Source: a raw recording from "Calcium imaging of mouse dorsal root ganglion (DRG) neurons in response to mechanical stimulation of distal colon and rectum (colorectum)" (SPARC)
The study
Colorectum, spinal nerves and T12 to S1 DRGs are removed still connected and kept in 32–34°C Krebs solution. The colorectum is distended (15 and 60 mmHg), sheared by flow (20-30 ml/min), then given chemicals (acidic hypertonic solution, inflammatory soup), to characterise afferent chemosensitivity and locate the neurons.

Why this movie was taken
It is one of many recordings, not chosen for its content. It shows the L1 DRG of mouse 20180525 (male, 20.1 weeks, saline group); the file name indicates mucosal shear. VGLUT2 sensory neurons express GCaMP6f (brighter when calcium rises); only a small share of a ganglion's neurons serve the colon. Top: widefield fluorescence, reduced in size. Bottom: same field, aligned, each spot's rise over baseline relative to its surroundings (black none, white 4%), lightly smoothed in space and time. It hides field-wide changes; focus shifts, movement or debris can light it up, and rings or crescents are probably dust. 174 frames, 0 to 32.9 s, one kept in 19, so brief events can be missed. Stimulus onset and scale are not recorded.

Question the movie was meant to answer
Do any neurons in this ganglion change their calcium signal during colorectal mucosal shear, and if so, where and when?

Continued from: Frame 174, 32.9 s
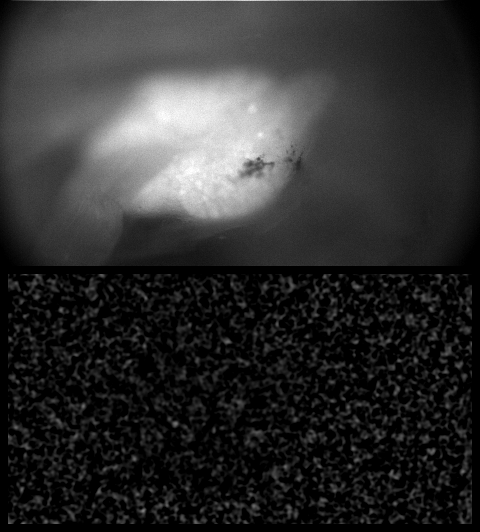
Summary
The L1 ganglion holds the somata of sensory neurons whose distant endings convert mechanical force into spikes. Spikes invading the soma let calcium in, and GCaMP6f brightens, then fades as calcium is cleared. Most neurons showed no detectable change.

A lower-lobe neuron produced a brief transient from about 3.4 s, peaking near 3.6 s and gone by about 5.5 s. What is almost certainly the same soma produced two more, peaking near 26.8 and 27.8 s, and neared the noise by 29.1 s. The small bright cell above the melanocytes rose slowly from about 1 s, stood out by 3.4 s, reached the map's ceiling by 6.8 s, fell clearly by 13.7 s and neared baseline at 15.4 s, with a weak second rise at about 20.5–23.4 s. The bright soma above it dimmed until about 5.3 s, recovered by 9.3 s, became clearly raised by 13.7 s, held until about 22 s, dropped to half by 23.2 s and then sank slowly. A small cell at the lower lobe's upper margin was weakly raised for most of the first 17 s, peaking near 10 s. The ganglion ended quiet.

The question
The movie answers this partly. A few neurons probably changed their calcium signal. The best evidence is the abrupt, soma-confined transients in the lower lobe near 3.6, 26.8 and 27.8 s: rises of about 4% within a frame or two, close to the 3% in 200 ms used to recognise responses in a comparable preparation (PMC6513768). Brief bursts also suit mucosal afferents, which are generally silent at rest (PMC6288476). The largest change is the cell above the melanocytes, followed by its upper neighbour. Both ramped too slowly to meet that criterion, but neither changed width as refocusing would require, so a slow calcium change is likelier than focus drift.

Whether shear caused any of this cannot be judged, because stimulus onset is not recorded. The first lower-lobe burst and the main ramp left the noise within about 0.4 s of each other, but the ramp had already begun, so this is weak evidence for a shared onset. In a recording of the same field probably made during distension, the cell above the melanocytes also fluctuated slowly, so its changes are not specific to shear. Spontaneous firing is possible, and silent cells cannot be called shear-insensitive.

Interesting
First, the two bright cells showed slow episodes of roughly 10 s each, moving in opposition at first, together from about 5.5 to 9.3 s, then in opposition again. They could be slowly adapting afferents, or calcium changes in stressed cells with high resting calcium; local movement is less likely but not excluded. A calcium-insensitive reference dye would test movement; blocking nerve conduction would test dependence on peripheral spikes.

Second, the lower-lobe transients came about 23 s apart, the later two separated by about 1 s, at one and the same soma. They may be clustered bursts driven by intermittent deformation or intrinsic firing. In the probable distension recording this soma appears to brighten late, beside a distinct, more active neighbour. If so, it may not be purely mucosal, though I am unsure. Full-rate traces from outlined somata, with repeated flow and distension on and off, would help.

Third, the small cell at the lobe's upper margin brightened weakly at the same site, with peaks near 10, 14 and 15.8 s and doubtfully at the end. It might fire at a low rate, but an edge artefact is equally plausible. Full-rate, motion-corrected traces compared with nearby edges, then nerve recording, would test this.

